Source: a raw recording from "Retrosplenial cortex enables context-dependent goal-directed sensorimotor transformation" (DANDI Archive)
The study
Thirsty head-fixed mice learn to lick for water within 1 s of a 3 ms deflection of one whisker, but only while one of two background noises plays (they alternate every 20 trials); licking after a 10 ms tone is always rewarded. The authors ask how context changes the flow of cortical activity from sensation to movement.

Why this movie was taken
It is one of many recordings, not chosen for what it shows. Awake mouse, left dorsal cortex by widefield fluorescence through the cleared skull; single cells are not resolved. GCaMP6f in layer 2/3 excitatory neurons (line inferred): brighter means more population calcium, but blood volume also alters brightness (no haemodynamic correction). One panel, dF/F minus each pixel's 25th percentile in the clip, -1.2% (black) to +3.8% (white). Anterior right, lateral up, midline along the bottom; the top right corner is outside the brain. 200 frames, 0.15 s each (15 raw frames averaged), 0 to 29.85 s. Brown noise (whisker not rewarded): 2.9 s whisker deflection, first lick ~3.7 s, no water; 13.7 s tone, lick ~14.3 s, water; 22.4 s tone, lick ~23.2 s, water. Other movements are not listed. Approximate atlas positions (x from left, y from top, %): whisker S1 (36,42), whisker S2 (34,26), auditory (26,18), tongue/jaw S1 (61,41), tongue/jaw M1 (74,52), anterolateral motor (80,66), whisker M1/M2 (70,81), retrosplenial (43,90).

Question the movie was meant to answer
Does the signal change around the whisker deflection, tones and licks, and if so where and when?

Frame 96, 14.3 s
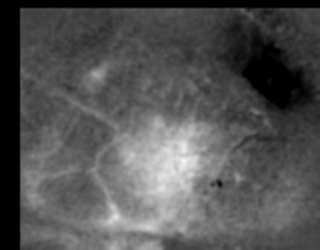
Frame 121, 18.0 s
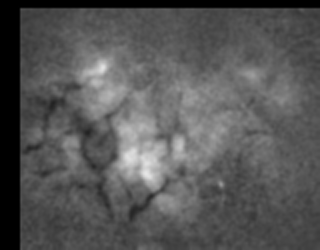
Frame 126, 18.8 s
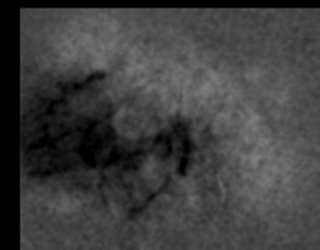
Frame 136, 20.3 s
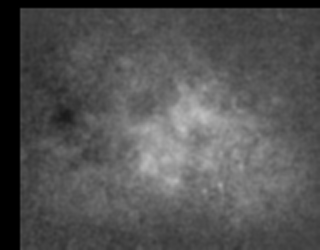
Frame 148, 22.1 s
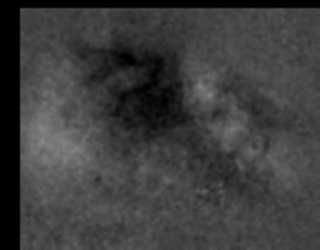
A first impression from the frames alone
The deepest trough follows in posterior cortex, not in the body cortex that was most active. Seen: body cortex stays near or above 3-3.8% during much of 16.2-17.9 s, while posterior cortex rises less. Yet at 19.5 s posterior cortex is below -1.2% and the former body core is only mildly dark. Established: blood volume usually rises around active tissue with a delay, and absorbs light. Inference: simple local blood filling predicts the opposite ranking. Possible explanations are residual body-cortex calcium masking its blood signal, drainage or supply that extends posteriorly, or a real drop in posterior firing after movement. This weakens the notes' simple reading that darkening retraces activity.

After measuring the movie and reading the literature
Visual cortex dims most after a body-cortex burst
After one of four bursts in this recording, the back of a mouse's cortex (probably visual) dimmed further below its usual level than the body area that had been brightest, but widened blood vessels explain at least part of the dimming, and a true dip in nerve-cell activity was not shown.

What cannot be settled comes first: without haemodynamic correction, unclipped values or a movement record, the cause of the posterior darkening is untested.

At 16-18 s this mouse shows a sustained brightening centred on probable limb and trunk cortex, with a weaker rise in posterior, probably visual, cortex. By 19.35 s posterior cortex is the darkest region, at or under the -1.2% display floor, while body cortex averages -0.63%. The ranking is in the pixels, but 96% of posterior pixels are clipped there.

It means less than it seems. It holds at one of four troughs in this movie and 4 of 20 across five GCaMP recordings; body cortex is lower in nine. Measured from peak, body cortex falls further in 18 of 20. In this event the two regions collapse together, by nearly the same amount, between 18.3 and 18.75 s (body 1.87 to -0.38, posterior 1.27 to -0.82). Posterior starts lower, and body cortex brightens again from about 19.5 s, so renewed activity probably masks its trough (inference).

Dark branching vessels, as dilating pial arteries should look, grow in both regions before the tissue dims. The GFP mouse, with no calcium reporter, shows rises, dark vessels and deep troughs too. Body cortex therefore did receive a vascular response.

One detail resists a simple arterial account. At 19.8 s posterior cortex is unclipped again, still near -0.65%, and the vessel pattern is gone (r = -0.10), whereas GFP posterior cortex at the same lag keeps r 0.52-0.69 in two of two events. The patch has a sharp medial edge at y 173-175, and the same line bounds a dark patch in the mouse's other recording. This suggests an areal calcium dip. Against it, GFP body cortex also dims to -0.65 to -0.98% without the vessel pattern in one of three events, fall and rise speeds match GFP, the map resemblance is not specific, and the lagged prediction model failed. There is one GFP animal.

Could processing create it? Averaging 15 raw frames, the per-pixel 25th-percentile baseline and the display floor shape the ranking and hide the depth, but would not create a second-long trough. This 30 s excerpt holds one such event.

The source paper concentrates on the first 120 ms after stimuli and does not discuss this in the passages found. V1 depolarisation then hyperpolarisation with arousal is known from voltage imaging (PMC5883328), as is uneven haemodynamic contamination (PMC12119086). I read this as a mixed, uncorrected signal and a new instance of known effects.

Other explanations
1. A real drop of posterior (visual) calcium as the main cause of the late, vessel-free tail: ~20%. For: lag-matched loss of imprint relative to GFP posterior; sharp edge on the same line in both recordings of this mouse. Against: vessel-free dimming also occurs in GFP body cortex; the onset still carries vessels (r 0.58-0.36); fall and rise speeds do not exceed GFP's (1st-percentile fall -0.89 vs -1.27% per frame; 99th-percentile rise 1.20 vs 1.29); map similarity to RD055b (r 0.87) is not specific, since single frames in other mice reach 0.85.
2. Drainage or supply extending posteriorly, blood alone: ~10%. For: posterior vessels are conspicuous early. Against: GFP troughs are deeper in body cortex at 4 of 4, though in one other mouse.
3. Display floor, per-pixel baseline, averaging: ~5% alone. They shape the word 'deepest' and hide posterior depth, but cannot make a trough spanning several unclipped and clipped frames.
4. Brain movement or stray light: unlikely; edge doublets and top-right flicker of 16.2-17 s are gone by 18.3-20 s (by eye).

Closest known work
Nearest: PMC5883328 (opened): voltage imaging in mice; running/arousal depolarises then hyperpolarises V1, with other patterns in limb, barrel and LM cortex, while haemodynamic signals correlate uniformly and negatively with running. Same: V1 can fall after an arousal-linked rise; neural effects differ by area. Differs: voltage, running, filters fitted over sessions. Left as new: only the body-versus-posterior ranking at one trough, and an unproven dip.
PMC12119086 (opened): GFP in V1 and ACC, two-photon and widefield; behaviour-linked haemodynamic changes as large as sensor signals and regionally uneven. Same: GFP rises and falls. Differs: no body/visual comparison.
PMC11209646 (opened): arousal couples differently to voltage and haemodynamics; strongest positive coupling in limb areas, mismatch prefrontal. Differs: no posterior mismatch.
PMC4922613 (not opened; abstract opening): visual-cortex haemodynamics has local and large global components. Same: blood need not follow local activity. Differs: intrinsic imaging.

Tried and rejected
Lagged linear prediction from each pixel's own past (0.9-4.2 s), four training sets: posterior 2.2-3.0 residual SDs below prediction, body within about 0.6, but the model explains nothing in this movie (R2 -0.07 to 0.01), so it is not evidence.
Level-matched vessel comparison with GFP: not lag-matched; replaced by a check, which keeps the difference in posterior cortex but finds vessel-free dimming in GFP body cortex.
Regions out of phase in their final fall: rejected; the fall is simultaneous. Posterior did dip earlier at 17.25-17.4 s, then partly recovered to about 1% at 18.3 s.
Fall/rise speed and map similarity: not discriminating.
Low vessel contrast at 19.2-19.65 s in posterior: clipping; only 19.8 s onward used.
First script failed on an import.

